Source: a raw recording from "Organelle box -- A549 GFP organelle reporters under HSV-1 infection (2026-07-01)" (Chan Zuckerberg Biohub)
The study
Live A549 human lung adenocarcinoma cells, each well carrying one GFP-tagged organelle marker, are left uninfected or given mCherry-tagged herpes simplex virus 1 (HSV-1) and imaged on a spinning-disk confocal.

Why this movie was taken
It is one of 16 fields of infected well B5 (MOI 3); 9 fields of uninfected well A5 are the control for this marker. Nobody chose it for what it shows. Four panels show one field: top left, GFP-tagged G3BP1 (stress granule marker), a maximum projection that may not span the cells' whole depth; top right, label-free phase reconstructed from brightfield, one plane; bottom left, the virus's mCherry, which fills infected cells, one plane; bottom right, Hoechst (DNA), one plane. There are 7 frames, at 0, 3, 6, 9, 12, 15 and 18 h after virus was added; 0.351 µm per pixel. Cells can move, divide or detach unseen between frames. Contrast is fixed, with gamma 0.7 for fluorescence; the brightest parts can saturate. Bleaching, drift and focus are uncorrected. Fields of one well may overlap and are not independent replicates.

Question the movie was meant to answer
Over 18 h after virus is added, do the G3BP1 signal, cell shape, viral mCherry and DNA stain change, and if so when and in which cells?

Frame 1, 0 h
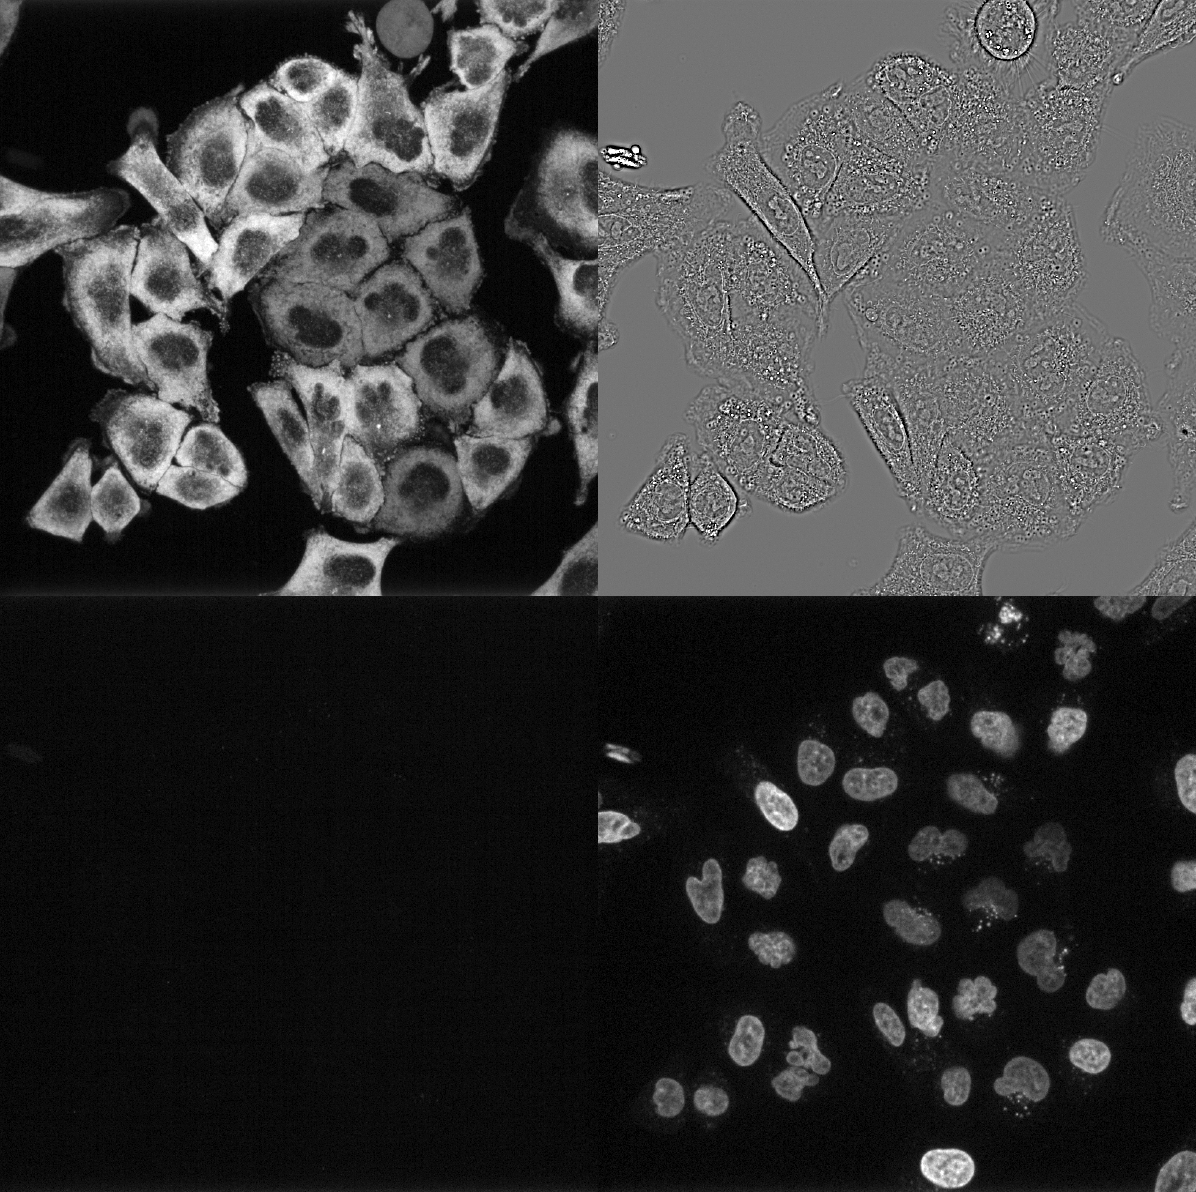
These A549 lung epithelial cells are growing as a cohesive, flattened island and are not yet making visible viral protein: mCherry is at background, as expected before incoming genomes are expressed. From other work, HSV-1 delivers its DNA to the nucleus, takes over transcription and builds replication compartments there, while viral proteins degrade host mRNA and restrain the PKR pathway (PMC9327678). G3BP1 is an RNA-binding protein that normally stays dispersed in the cytoplasm. When translation initiation stalls, it condenses with untranslated mRNA into stress granules, so this movie can test whether infection triggers, or the virus blocks, that response.

At present G3BP1 is diffuse in the cytoplasm and largely excluded from nuclei, with no widespread granules, so most cells show no sign of translational arrest; a few small specks in a lower-island cell are too sparse to interpret. A central group of cells carries less G3BP1-GFP than its neighbours, probably because reporter expression varies between clones.

Many nuclei are already lobed or indented, and some have Hoechst-positive specks beside them, possibly dye in lysosomes. Uninfected A549 cells of the same line show both features, so neither is a viral effect. One rounded cell at the island's upper edge is more likely dividing than dying: its DNA is condensed into bright clumps, G3BP1 fills it evenly without a nuclear shadow, and it is held by retraction fibres, just as mitotic cells look in the uninfected well. The clumps are irregular, so an abnormal division or early death is not excluded.

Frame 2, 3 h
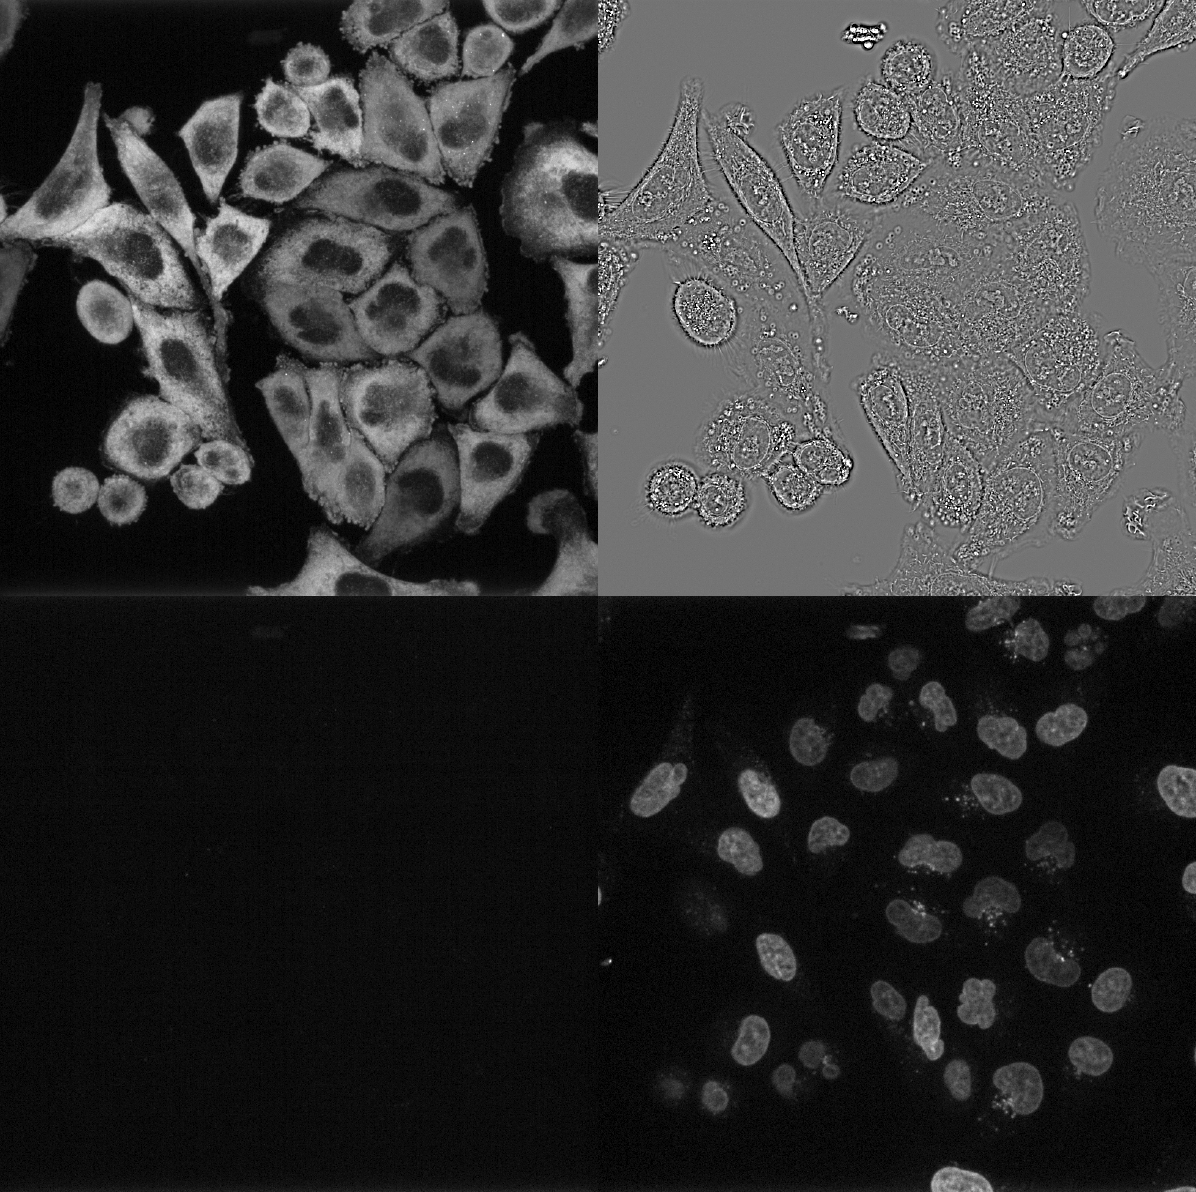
The cells at the island's edges are loosening their hold on substrate and neighbours before any viral mCherry is detectable. The lower-left pair, previously angular and spread, has become two spheres; the neighbouring pair and several upper-edge cells have also contracted, opening gaps between them. Many remaining margins are beaded, as expected of retracting edges. The low-expressing central cells stay spread and joined, so the response is uneven, and the area the cells cover has hardly changed. Uninfected cells stay spread and joined over the same three hours and cover as much ground or more, so a stress shared by both wells is unlikely. Exposure to the virus or its inoculum is the better explanation, perhaps as incoming or immediate-early proteins disturb adhesion and actin.

G3BP1 stays mostly diffuse and cytoplasmic. Tiny specks in a few upper cells fall short of a stress granule response. Its typical intensity falls by about a sixth, against 6% or less in uninfected fields, so bleaching alone probably does not explain the dimming.

Where the rounded upper-edge cell sat, spread cells now lie, which fits completed division better than death. The newly rounded cells' nuclei look small and faint, probably partly because they have lifted out of the Hoechst plane. The oval cell on the left is therefore probably detaching; it still excludes G3BP1 from its nucleus and shows no condensed chromosomes, which argues against mitosis.

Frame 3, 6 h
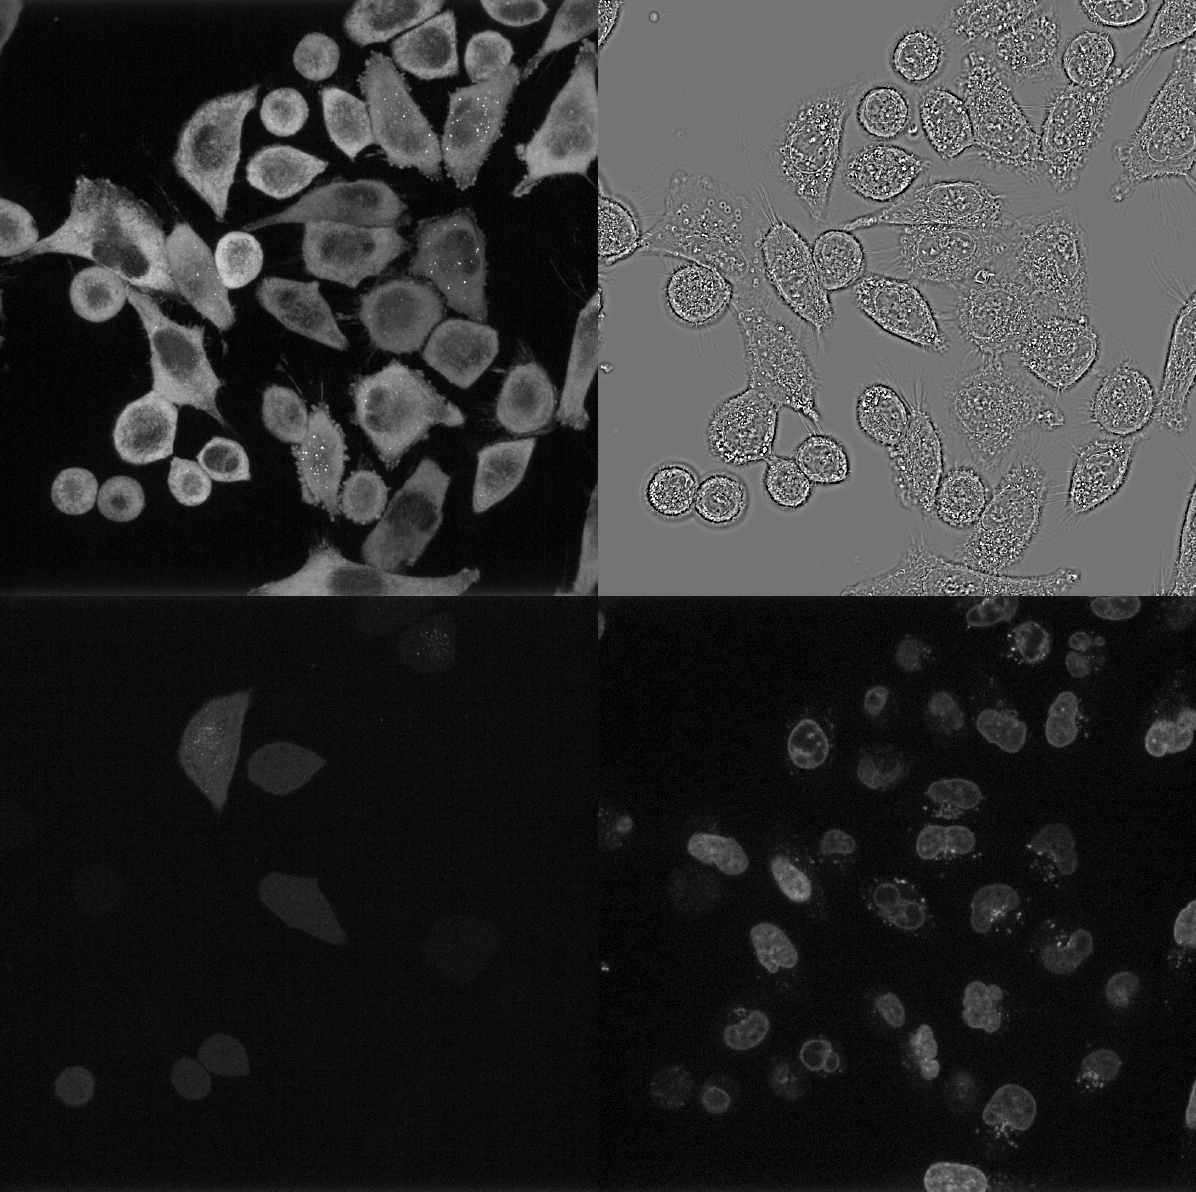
Infection has crossed into detectable viral expression: mCherry now fills about six cells, with fainter signal in a few others. Several of these have emptied nuclear interiors, with Hoechst-stained chromatin pushed to the rim and around dark pockets, clearest in the crescent-shaped upper cell and the spindle-shaped central cell. Expanding viral replication compartments are the likely cause.

The island has come apart into contracted cells trailing fine retraction fibres, and the ground they cover falls from about 59% to 45% of the field. One of the lower-left pair and the left oval cell, rounded at 3 h, now carry mCherry, which supports early virus-driven rounding. Many mCherry-negative cells have contracted too. Uninfected cells instead keep spreading and dividing as islands over these hours, so the contracted negative cells are probably at an earlier stage of infection or responding to signals from infected neighbours, rather than to culture conditions.

G3BP1 forms distinct puncta in about five cells, all without evident mCherry, while clearly mCherry-positive cells stay diffuse. Uninfected cells show only occasional specks, so the puncta belong to the infected culture. These may be small stress granules that the virus suppresses once its proteins accumulate, but cells this few cannot establish it.

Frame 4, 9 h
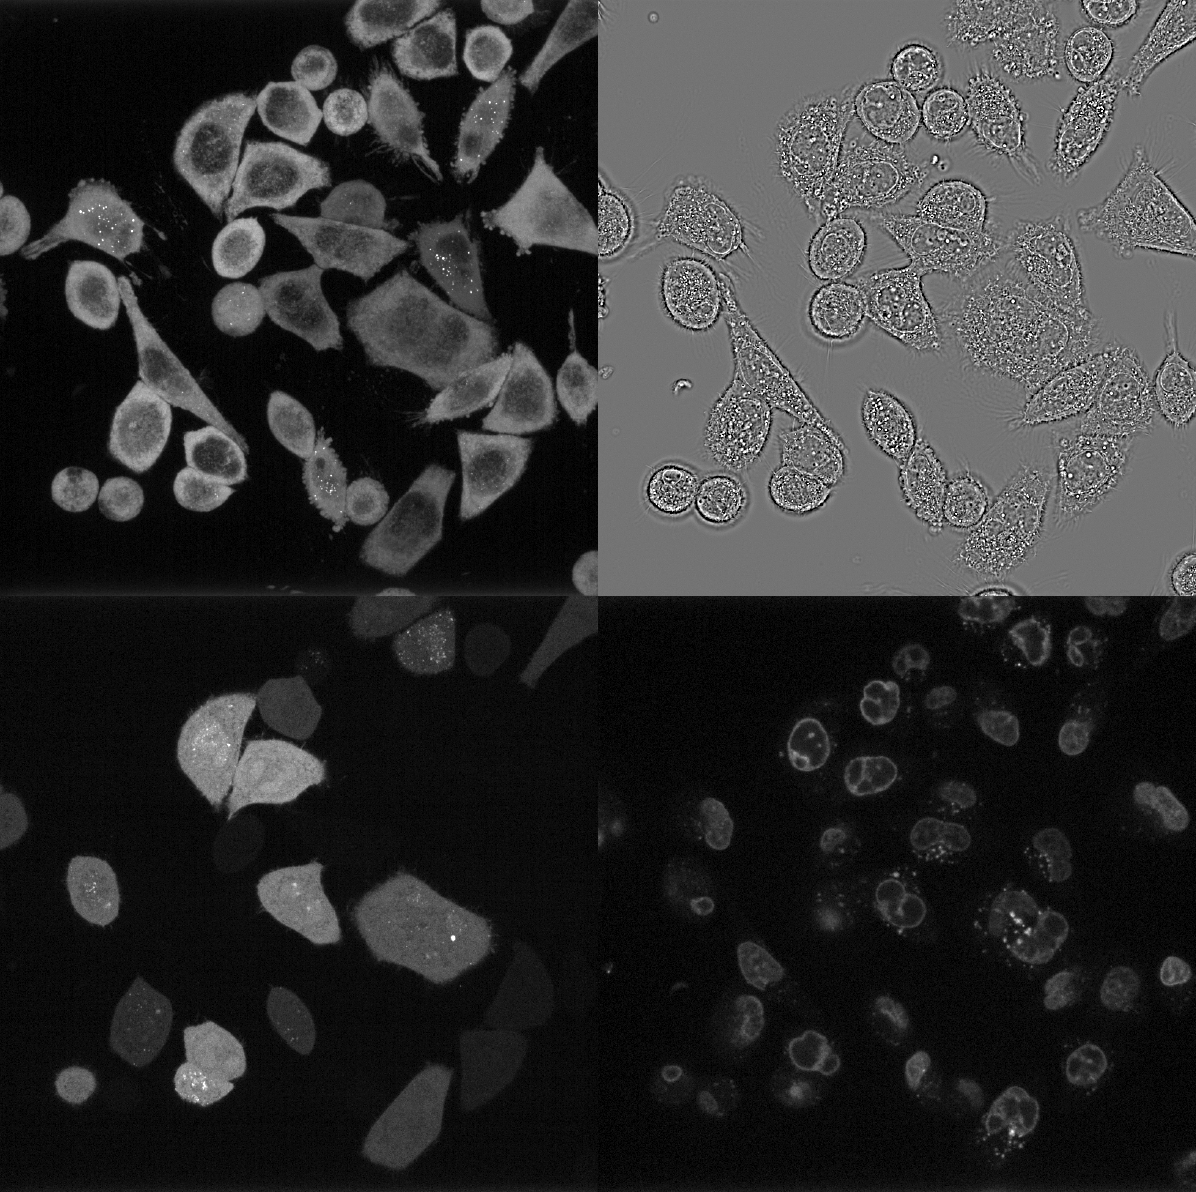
Viral expression is now accelerating and recruiting more cells. mCherry has risen strongly in the cells positive at 6 h and appears in many others, some faintly, so cells are entering expression at different times. Nuclear remodelling follows: the lower-island cell, mCherry-negative with a filled nucleus at 6 h, now has both mCherry and dark Hoechst pockets, supporting expanding replication compartments.

Two central neighbours now appear as one large mCherry-positive cell containing both nuclei. Viral glycoproteins may have fused them, though close overlap could look similar.

G3BP1 puncta persist or strengthen in several contracted, spiky cells without evident mCherry, and have newly appeared in the formerly broad left cell. Strongly positive cells remain mostly diffuse, which fits viral suppression of stress granules, though abortive infection or bystander stress could cause the puncta.

Several mCherry-positive cells have re-spread, including one round at 6 h, so the early rounding I linked to virus is not simply progressive detachment.

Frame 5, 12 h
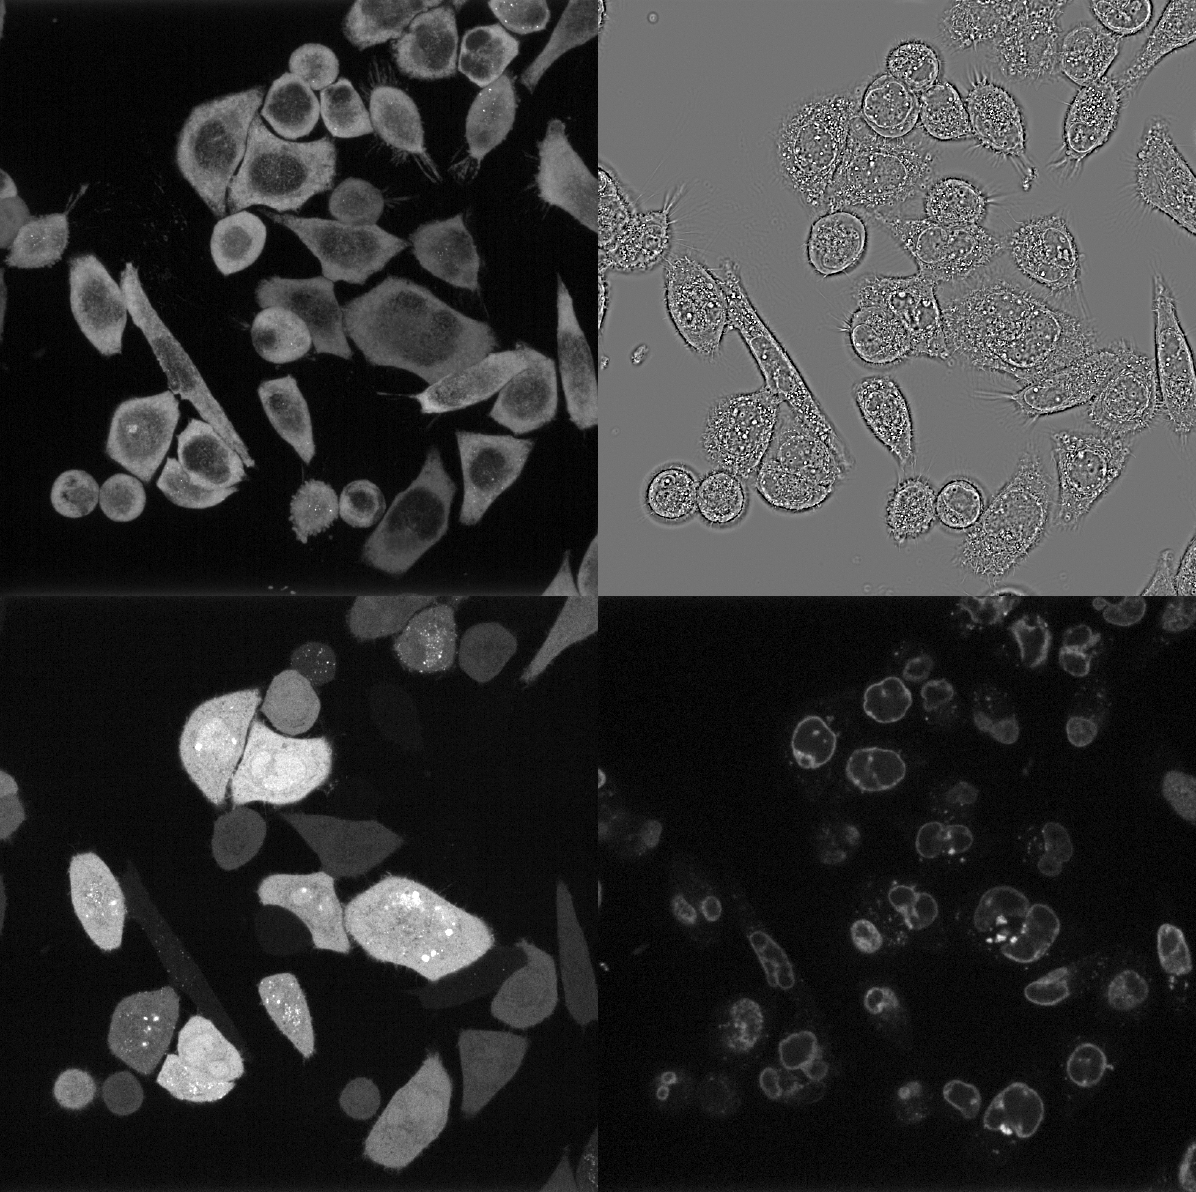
Viral expression is amplifying and reaching late starters. mCherry has risen sharply in the established cells and is newly faint in others, including the central triangular cell and the long spindle cell, whose previously filled nucleus now has dark pockets. In the upper cells, nuclei subdivided at 9 h are now smooth ovals with a thin Hoechst rim, probably because replication compartments have enlarged and merged. mCherry brightens throughout the large binucleate cell, consistent with shared cytoplasm. Its bright mCherry bodies may be lysosomes, where mCherry resists acid, or protein aggregates.

G3BP1 puncta have largely faded, even in the right-central and upper-right cells that still lack evident mCherry. My link between suppression and visible viral protein therefore weakens: a transient stress may have resolved, or early viral proteins may act below mCherry detection. Strongly positive cells keep diffuse cytoplasmic G3BP1, with no late stress granule response. Most remain attached, and some are broadly spread, so advanced nuclear infection has not yet meant detachment.

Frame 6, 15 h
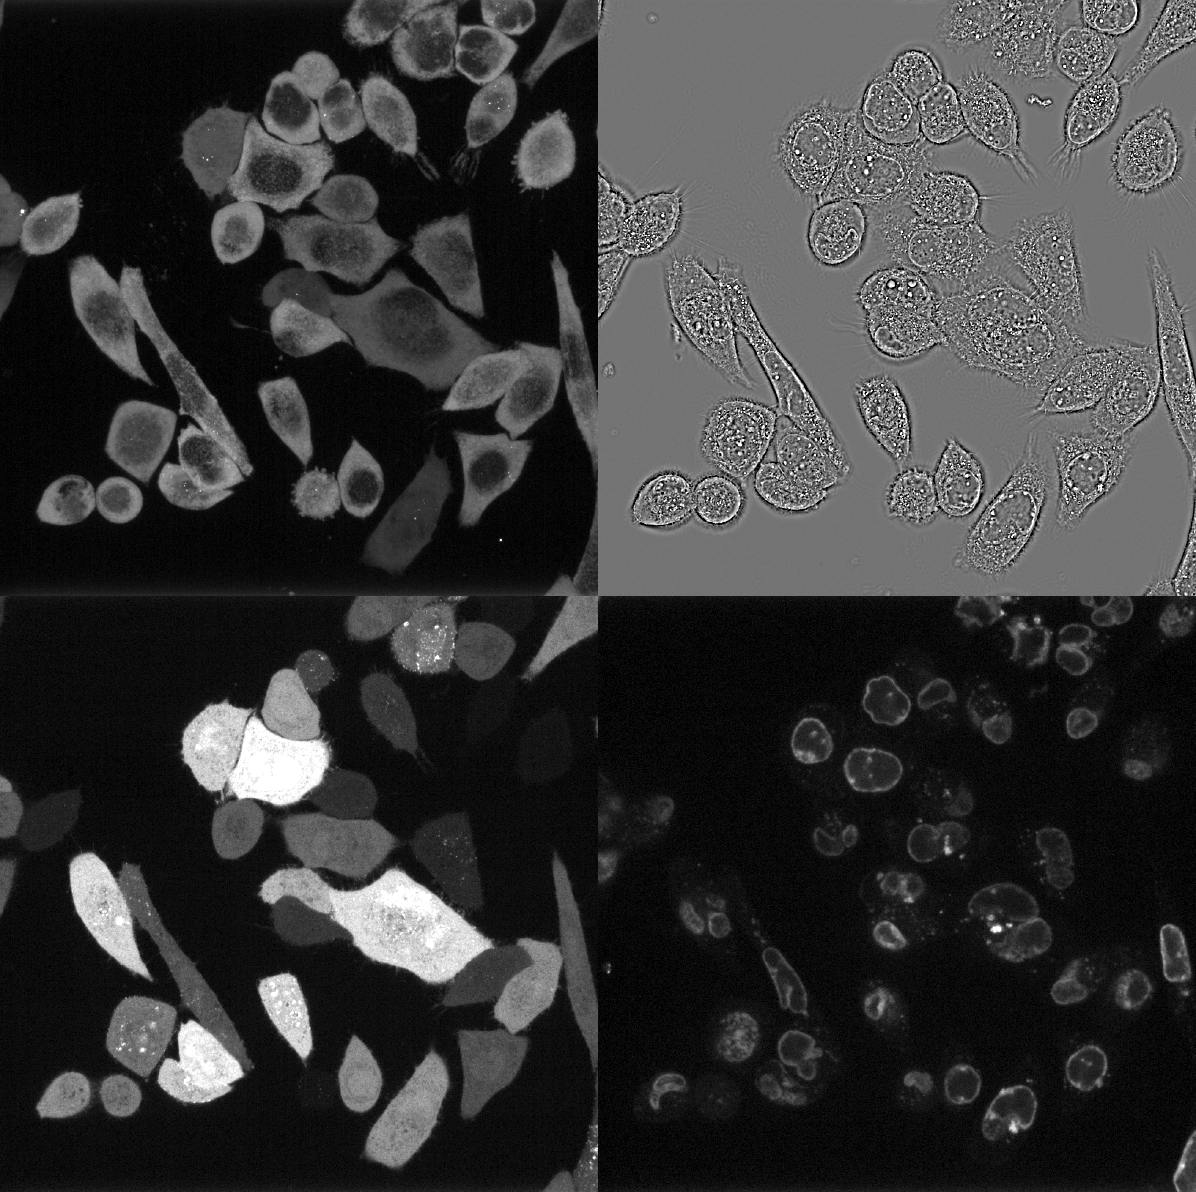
Viral expression has now reached nearly all cells, and in some advanced ones G3BP1 dims and is no longer kept out of the nucleus. In the upper half-moon cell, cytoplasmic G3BP1-GFP falls by over a third while signal over the nucleus rises by about half, so the two become equal and the dark nuclear outline vanishes; its mCherry stays high and its margin contracts. The spread lower-right cell and the small cell beside the binucleate one change in the same way. Part of the cytoplasmic drop is therefore probably redistribution into the nucleus, as if the nuclear barrier had become leaky. In other work HSV-1 dilates nuclear pores and impairs the envelope (PMC6584977). The average over the half-moon cell also falls, so some protein is probably lost as well; retained mCherry argues against simple leakage from the cell. The equally advanced bright neighbour keeps G3BP1 in its cytoplasm and a dark nucleus, so viral load alone does not explain the change.

The right-central cell, punctate earlier, is now faintly mCherry-positive and has re-spread; the spiky upper cell, barely positive at 12 h, has brightened, and the upper-right cell is marginally positive. This favours their having been infected below detection over purely bystander stress, though later infection remains possible. No G3BP1 granule wave returns, although a few specks remain in single cells, some of them mCherry-positive.

In the long spindle cell, the separate nuclear pockets have opened into a largely continuous hollow, consistent with replication compartments merging. The lower round cell has elongated as its mCherry rose, again separating infection from progressive rounding.

